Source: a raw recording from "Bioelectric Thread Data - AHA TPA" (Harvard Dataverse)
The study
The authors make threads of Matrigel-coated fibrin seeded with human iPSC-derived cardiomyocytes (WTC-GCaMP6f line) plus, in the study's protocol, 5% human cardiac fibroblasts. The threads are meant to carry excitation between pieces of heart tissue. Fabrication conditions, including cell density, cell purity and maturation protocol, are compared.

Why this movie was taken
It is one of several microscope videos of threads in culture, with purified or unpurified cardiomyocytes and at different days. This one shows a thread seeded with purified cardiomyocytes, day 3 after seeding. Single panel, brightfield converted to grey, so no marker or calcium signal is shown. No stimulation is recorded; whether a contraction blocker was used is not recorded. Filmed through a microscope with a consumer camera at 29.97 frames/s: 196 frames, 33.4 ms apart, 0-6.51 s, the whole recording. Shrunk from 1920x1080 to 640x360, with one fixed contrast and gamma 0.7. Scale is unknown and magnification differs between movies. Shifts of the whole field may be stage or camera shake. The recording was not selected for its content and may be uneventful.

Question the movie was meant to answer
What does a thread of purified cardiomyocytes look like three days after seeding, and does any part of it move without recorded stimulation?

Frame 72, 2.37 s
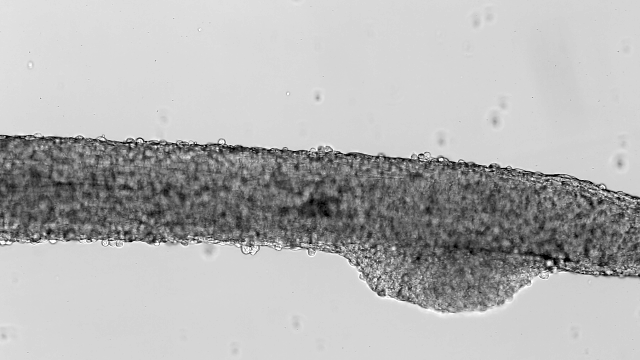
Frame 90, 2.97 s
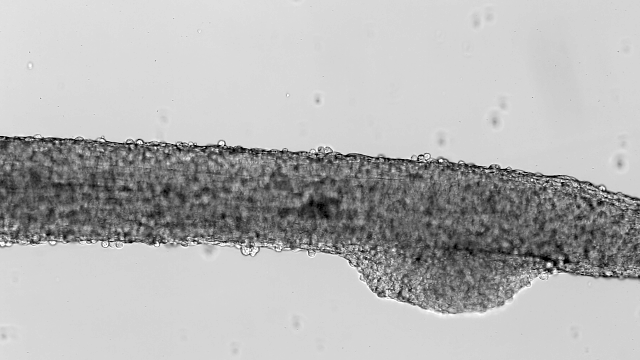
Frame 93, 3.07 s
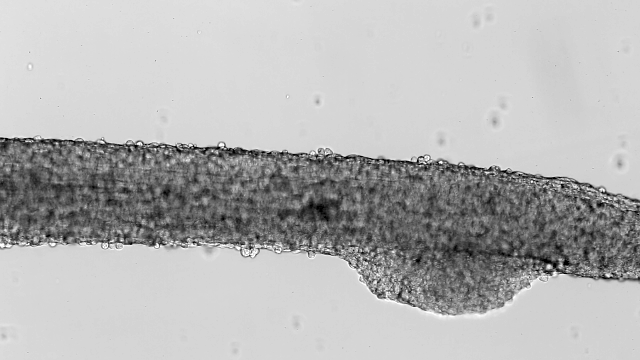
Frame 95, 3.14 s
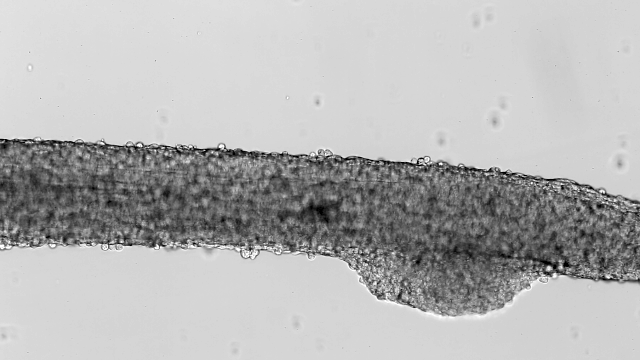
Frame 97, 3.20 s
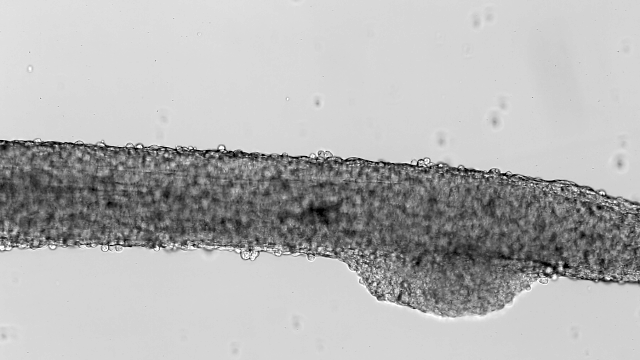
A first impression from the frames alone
A particle in the medium appears to turn toward the lobe's flank before the thread does. Seen in frames: between about 2.6 and 3.0 s the thread is still displaced away from the lobe's flank. The soft dark particle already appears at, then slightly beyond, its starting position toward the lobe's flank. The small refractile particle near it stays closer to the thread's timing. The notes record that one particle missed the outward swing, but not this lead. Established: in slow viscous flow, fluid dragged by a moving thread should move almost in phase with it. Inference: some of the medium may have been moving first, through an external flow or another part of the thread beyond the field, and the two particles may lie in differently moving layers. This bears directly on whether the excursion is a beat. The shifts are small, so the lead needs measuring.

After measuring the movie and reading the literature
Specks near heart thread share its swing unequally
When a heart-cell thread swung one way and then the other, a dark speck in the liquid skipped the first swing and joined only the second, so it looked ahead of the thread although both began that second swing almost together; this was seen in one swing of one movie and its cause was not tested.

Limits first. This is one event in one movie. The pattern was not found in the day 7 thread (0 of 5 particles), and its cause cannot be tested here: no depth measurement, blocker, flow control or wider view exists.

The thread makes one slow two-way swing in 6.5 s. Margin cells leave rest at frame 61, go 3.4-3.9 px away from the lobe's flank by 77-78, cross rest at 92-93, overshoot by 6.3-7.2 px at 107 and relax by about 145.

The reader saw the dark particle correctly. It stays within 0.3 px of rest during the outward swing, starts towards the lobe's flank at frame 77, and is 3.7 px along when the thread crosses rest. Its half-peak is 5-6 frames, about 0.2 s, early. Core and both halos move together, so this is displacement and not blur. The small refractile particle is much closer to the thread, crossing rest 3-4 frames early.

The inference that this part of the medium moved first is not supported. Inward motion starts at frame 77 in the particle and 79 in the thread, and the event as a whole begins with the thread. The particle is ahead because it never went out. On the return leg it matches the thread (ratio 1.06).

The inference of differently moving regions is supported within this event. Of 15 moving medium particles, 2 go inward only, 3 outward only and 10 do both in graded shares. Two time courses hold 99.7% of the variance of 20 tracks, and a leave-one-out fit reproduces 15 of 15 particles to 0.33 px or better; the thread trace, scaled and shifted, misses the dark particle by 1.72 px. Against a strict reading, 4 of 13 non-basis particles fit the thread trace alone as well or better. Two time courses do not prove two sources.

Camera or stage shake cannot be the whole cause, since one rigid shift cannot produce both one-way groups. No frames are duplicated and no particle checked is frozen, so compression is unlikely. A sharpness change near frames 103-121 suggests some out-of-plane motion. The movie is shrunk threefold and is a single optical projection, so particles at different depths are superimposed; that may be why neighbours differ.

Whether the swing is a beat remains open. Lengthwise shifts stay at or below about 0.2 px at the outward peak; strain at the inward peak could not be measured. Elsewhere particles tend to be late: 1 of 1 in day 5 over two beats, 4 of 5 in day 7 at half-peak. The paced movie gave no usable lag.

The record does not discuss this, and no source paper was found. The nearest opened paper, PMC6004416, measures strain and rate on similar threads. The result is mainly a caution: one debris particle is not a safe clock for thread motion.

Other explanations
1) Change of blur: rejected for the dark particle, core and 2 of 2 halos move together. <0.02.
2) Camera, stage or refocus as sole cause: a single rigid shift cannot give 2 inward-only and 3 outward-only particles. Sharpness rises about 5% near frames 103-121, so some out-of-plane motion is likely and may add to apparent shifts. About 0.05 as sole cause.
3) Compression or resizing holding particles back: no duplicate frames, no exactly frozen steps around the 4 particles checked, largest step 0.38-0.85 px. The full-resolution file was not available. About 0.03.
4) Flow reaching the dark particle first and then pushing the thread (the reader's inference): the event starts with the thread at 61 while this particle is still, and inward onsets differ by 2 frames. Possible for the second push alone. About 0.15.
5) Thread motion dragging nearby fluid, as sole cause: a scaled, shifted thread trace fails for the dark particle; particles in day 5 (1 of 1) and day 7 (4 of 5 at half-peak) are late, not early. But 4 of 13 non-basis particles fit the thread trace alone as well as or better than the two-trace fit. About 0.15.
6) Particles tied to strands or another thread segment: not testable. About 0.15.
Options 4-6 are possible drivers and overlap with the main explanation.

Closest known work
PMC6004416 (passages opened) is the nearest: human pluripotent stem cell cardiomyocytes on fibrin microthreads, contraction within 7 days, speckle tracking of strain and beat rate. Same kind of construct; no comparison of medium particles with the thread in the passages read. Left as new: only a description of unequal, two-part particle motion beside one thread in one event.
PMC12004430 (one passage returned; abstract): iPSC-cardiomyocyte ventricle with pulsatile flow; the passage gives no particle timing against tissue.
PMC10952219 (not opened; abstract): flow in swirled culture wells, no cardiac tissue.
PMC13492994 (not opened; abstract): brightfield displacement analysis of cardiac microbundles; no medium tracers in the abstract.

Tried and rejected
WITHDRAWN from my first draft: that two day 7 particles largely miss the first swing. Scaled to their own second swing, (120,245) has ratio 0.15, like the nearest thread point (0.12); only (350,331) is low.
CORRECTED: soft spots are 6 of 8 within 0.20 px, not all within 0.2.
AGAINST MY READING: the two-trace fit is no better than the scaled thread trace in 4 of 13 non-basis particles: (440,40), (467,50), (57,280), (267,274). Day 7 particles show no clear lead.
LIMITS: (587,352) lies near the frame edge. (393,97) is still at -0.7 px at frames 100-115, so it returns late. The (370,121) onset is unreliable, in the thread's halo (strict threshold frame 87, yet 0.8 px displaced at 73). Patch correlation inside the thread locks onto wrong texture at the inward peak, so no strain is claimed there. (208,251) swapped targets at the margin and is excluded. The paced-movie phases were -98 to -122 degrees in 3 clearly moving spots and 16 in one weak one, with low coherence and unsettled direction, so no lag is claimed. Day 5 particle was located to whole pixels. Checks failed and were rerun.

